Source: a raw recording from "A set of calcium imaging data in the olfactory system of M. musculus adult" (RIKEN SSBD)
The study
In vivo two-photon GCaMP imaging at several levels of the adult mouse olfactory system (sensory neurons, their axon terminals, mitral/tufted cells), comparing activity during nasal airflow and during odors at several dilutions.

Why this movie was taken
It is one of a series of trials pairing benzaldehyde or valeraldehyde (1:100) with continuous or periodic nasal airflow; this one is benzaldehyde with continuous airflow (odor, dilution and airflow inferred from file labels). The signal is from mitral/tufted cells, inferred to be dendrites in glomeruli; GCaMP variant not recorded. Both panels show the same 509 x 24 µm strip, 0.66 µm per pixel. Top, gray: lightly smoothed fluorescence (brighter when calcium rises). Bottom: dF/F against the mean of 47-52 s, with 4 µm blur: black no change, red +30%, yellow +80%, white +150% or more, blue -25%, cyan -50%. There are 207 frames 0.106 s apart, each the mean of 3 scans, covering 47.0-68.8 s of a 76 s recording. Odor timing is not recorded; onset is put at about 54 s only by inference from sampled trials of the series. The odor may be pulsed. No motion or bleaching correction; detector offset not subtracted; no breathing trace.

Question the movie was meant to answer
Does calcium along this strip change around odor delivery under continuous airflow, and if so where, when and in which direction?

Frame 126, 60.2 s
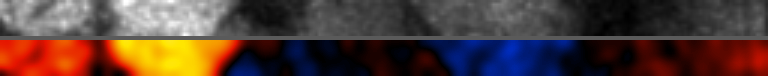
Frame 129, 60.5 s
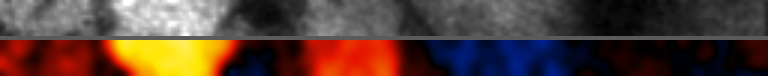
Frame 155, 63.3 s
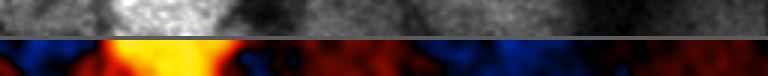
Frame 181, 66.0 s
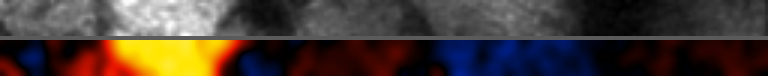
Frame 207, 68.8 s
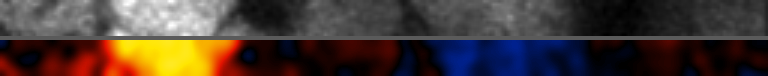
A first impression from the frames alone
One glomerulus holds about 80% elevation for 8 s after the rhythm ends, without visible decay. Seen: the second territory stays near 80% above baseline from 60.7 to 68.8 s, while the first and far end return near baseline and the third relaxes slowly. Established knowledge: GCaMP decay is normally too fast to hold a flat level this long, and fast decay is visible here in the third. From the notes, other benzaldehyde trials show the same plateau while the smaller valeraldehyde response fades in 3-5 s, so a focus shift alone is unlikely. Inference: lingering odor on high-affinity receptors, persistent sensory firing, or a self-sustaining tuft state (recurrent glutamate, persistent inward current) could hold it. The flatness suggests saturation or bistability as much as slow odor clearance.

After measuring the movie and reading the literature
One smell-processing glomerulus stays active after benzaldehyde ends
In four of four benzaldehyde trials, the output-cell dendrites of one glomerulus in a mouse's olfactory bulb stayed bright for at least eight seconds after the odor-driven rhythm stopped, whereas after another odor, in two of two trials, the same glomerulus dimmed within a few seconds.

The cause of this plateau cannot be tested with these movies: there is no odor measurement, sensory-terminal image, blank trial, reference channel, or frame after 68.8 s. What can be tested is whether it is there, and it is.

In this strip of mitral/tufted dendrites several glomeruli respond to benzaldehyde with a rhythm of about 0.6 s. When it stops near 60.7 s, the first territory falls slightly below baseline and the third relaxes over about 4.6 s, but the second stays at +80% and is still at +78% eight seconds later. This holds in 4 of 4 benzaldehyde trials, with 70 of 70 late frames above every pre-odor frame in each, and in 0 of 2 valeraldehyde trials, where the same glomerulus decays with time constants of 1.5-2.1 s. Two of the four do decline slowly, con 9 the more so. All movies show one field, so this is one glomerulus in apparently one mouse.

Blurring and three-scan averaging are far too short and narrow to make such a plateau, and the unnormalised gray panel shows it. Clipping is minor in the main movie and the edges do not move. T2 texture does change between before and after (correlation 0.71), and there is no reference channel, so a small focus change remains possible, but not one that picks an odor. Dye saturation is unlikely, because onset peaks are well above the plateau and rhythm rides on the same mean during odor.

In the two periodic trials, this glomerulus's airflow rhythm falls to about a quarter of its pre-odor size, while the far end and fourth territory follow air more strongly than before. But the first territory, which is suppressed, also halves. Reduced airflow following is therefore strongest here, not unique to it.

I favour prolonged sensory drive, most simply odor lingering on a high-affinity receptor, at about 55%. Against it, T1 and the far end stop within about a second. Published glutamate imaging shows slow, odor- and glomerulus-specific return after offset. A latched dendritic state is possible: mitral responses can outlast sensory input by seconds, but fast recurrent excitation between external tufted cells seems limited, and a light-driven glomerulus mostly follows its stimulus.

Persistent mitral discharge after odor is known by the title of a 2009 paper that I could not open (cited), and the likely source paper, also not available, may plot these traces. What remains is a clean, repeatable example of a known kind. Sensory-terminal imaging, lower dilutions and the remaining seconds of the recordings would decide the cause.

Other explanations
1. Sensory neurons keep firing after odor has gone (slow transduction or unbinding): about 17%; not separable here from lingering odor.
2. Self-sustaining or bistable tuft state: about 18%. For: flatness in 2 of 4 trials; mitral responses outlasting sensory input by seconds (PMC6597857). Against: pulse-locked dips during odor do not switch it off; slow decay in 2 of 4 trials; little fast recurrent excitation among external tufted cells (PMC8664379), though that paper mentions glomerulus-wide long-lasting depolarizations.
3. Indicator saturation: under 5%. T2 exceeds the plateau at onset (gray 1.46 vs 1.18; about 2.1 vs 1.2 in per 11) and carries rhythm at the same mean. Partial compression at high level could shrink the rhythm somewhat.
4. Focus shift or display artefact: about 2%. Odor-specific, repeated, edges stable; but no reference channel, and texture correlation 0.71.
5. Slow calcium extrusion after a large load: about 3%. Valeraldehyde decay is fast but from a smaller response (gray about 0.5), so load dependence is untested.

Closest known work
Nearest that I opened: PMC6597857 (passages): mitral responses to one artificial inhalation outlast any sensory input, often beyond 4 s. Same: M/T calcium outlasting the stimulus. Left as new: a flat plateau of 8 s or more filling one glomerulus after one odor and not another, with reduced airflow following.
PMC8059884 (opened, passages): glutamate onto M/T dendrites in some glomeruli returns slowly after offset, odor- and glomerulus-specific; different sensor. It cites Matsumoto 2009, 'Odor-induced persistent discharge of mitral cells in the mouse olfactory bulb', the closest by title, not opened.
PMC13066794 (opened, passages): odor-specific post-odor activity in M/T glomeruli, mostly inverted; T1 and T4 here resemble that, T2 does not.
PMC6175855 (opened, passages): light-driven single glomerulus; neuropil follows the stimulus, mitral decay about 1.7 s, a few cells outlast it.
PMC8664379 (opened, passages): limited recurrent excitation.
PMC3578271, PMC3610170, PMC5890244, PMC13116878: opened, passages; no match there.
PMC3761593 (Patterson 2013, afterimage) and PMC6772924 (Carlson 2000): tried, not open.

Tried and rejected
Indicator saturation, clipping, frozen frames, lateral drift as the cause: tested and rejected.
Own earlier statement that the neighbours return to following airflow: corrected; true of far end and T4, not of T1.
No step at the end of the rhythm: true in con trials; the periodic trials show a small fast fall (fit 0.11 and 0.31, tau 0.3 s), which is the last cycle's peak.
Carry-over: within each same-odor pair, T2 baseline relative to T1 is higher in the higher-numbered file (0.83 to 1.06, 0.68 to 0.96, 0.94 to 1.03), but trial order and gaps are unknown and T1 changes too. Not claimed.
Ten searches used; no open paper showed this combination.

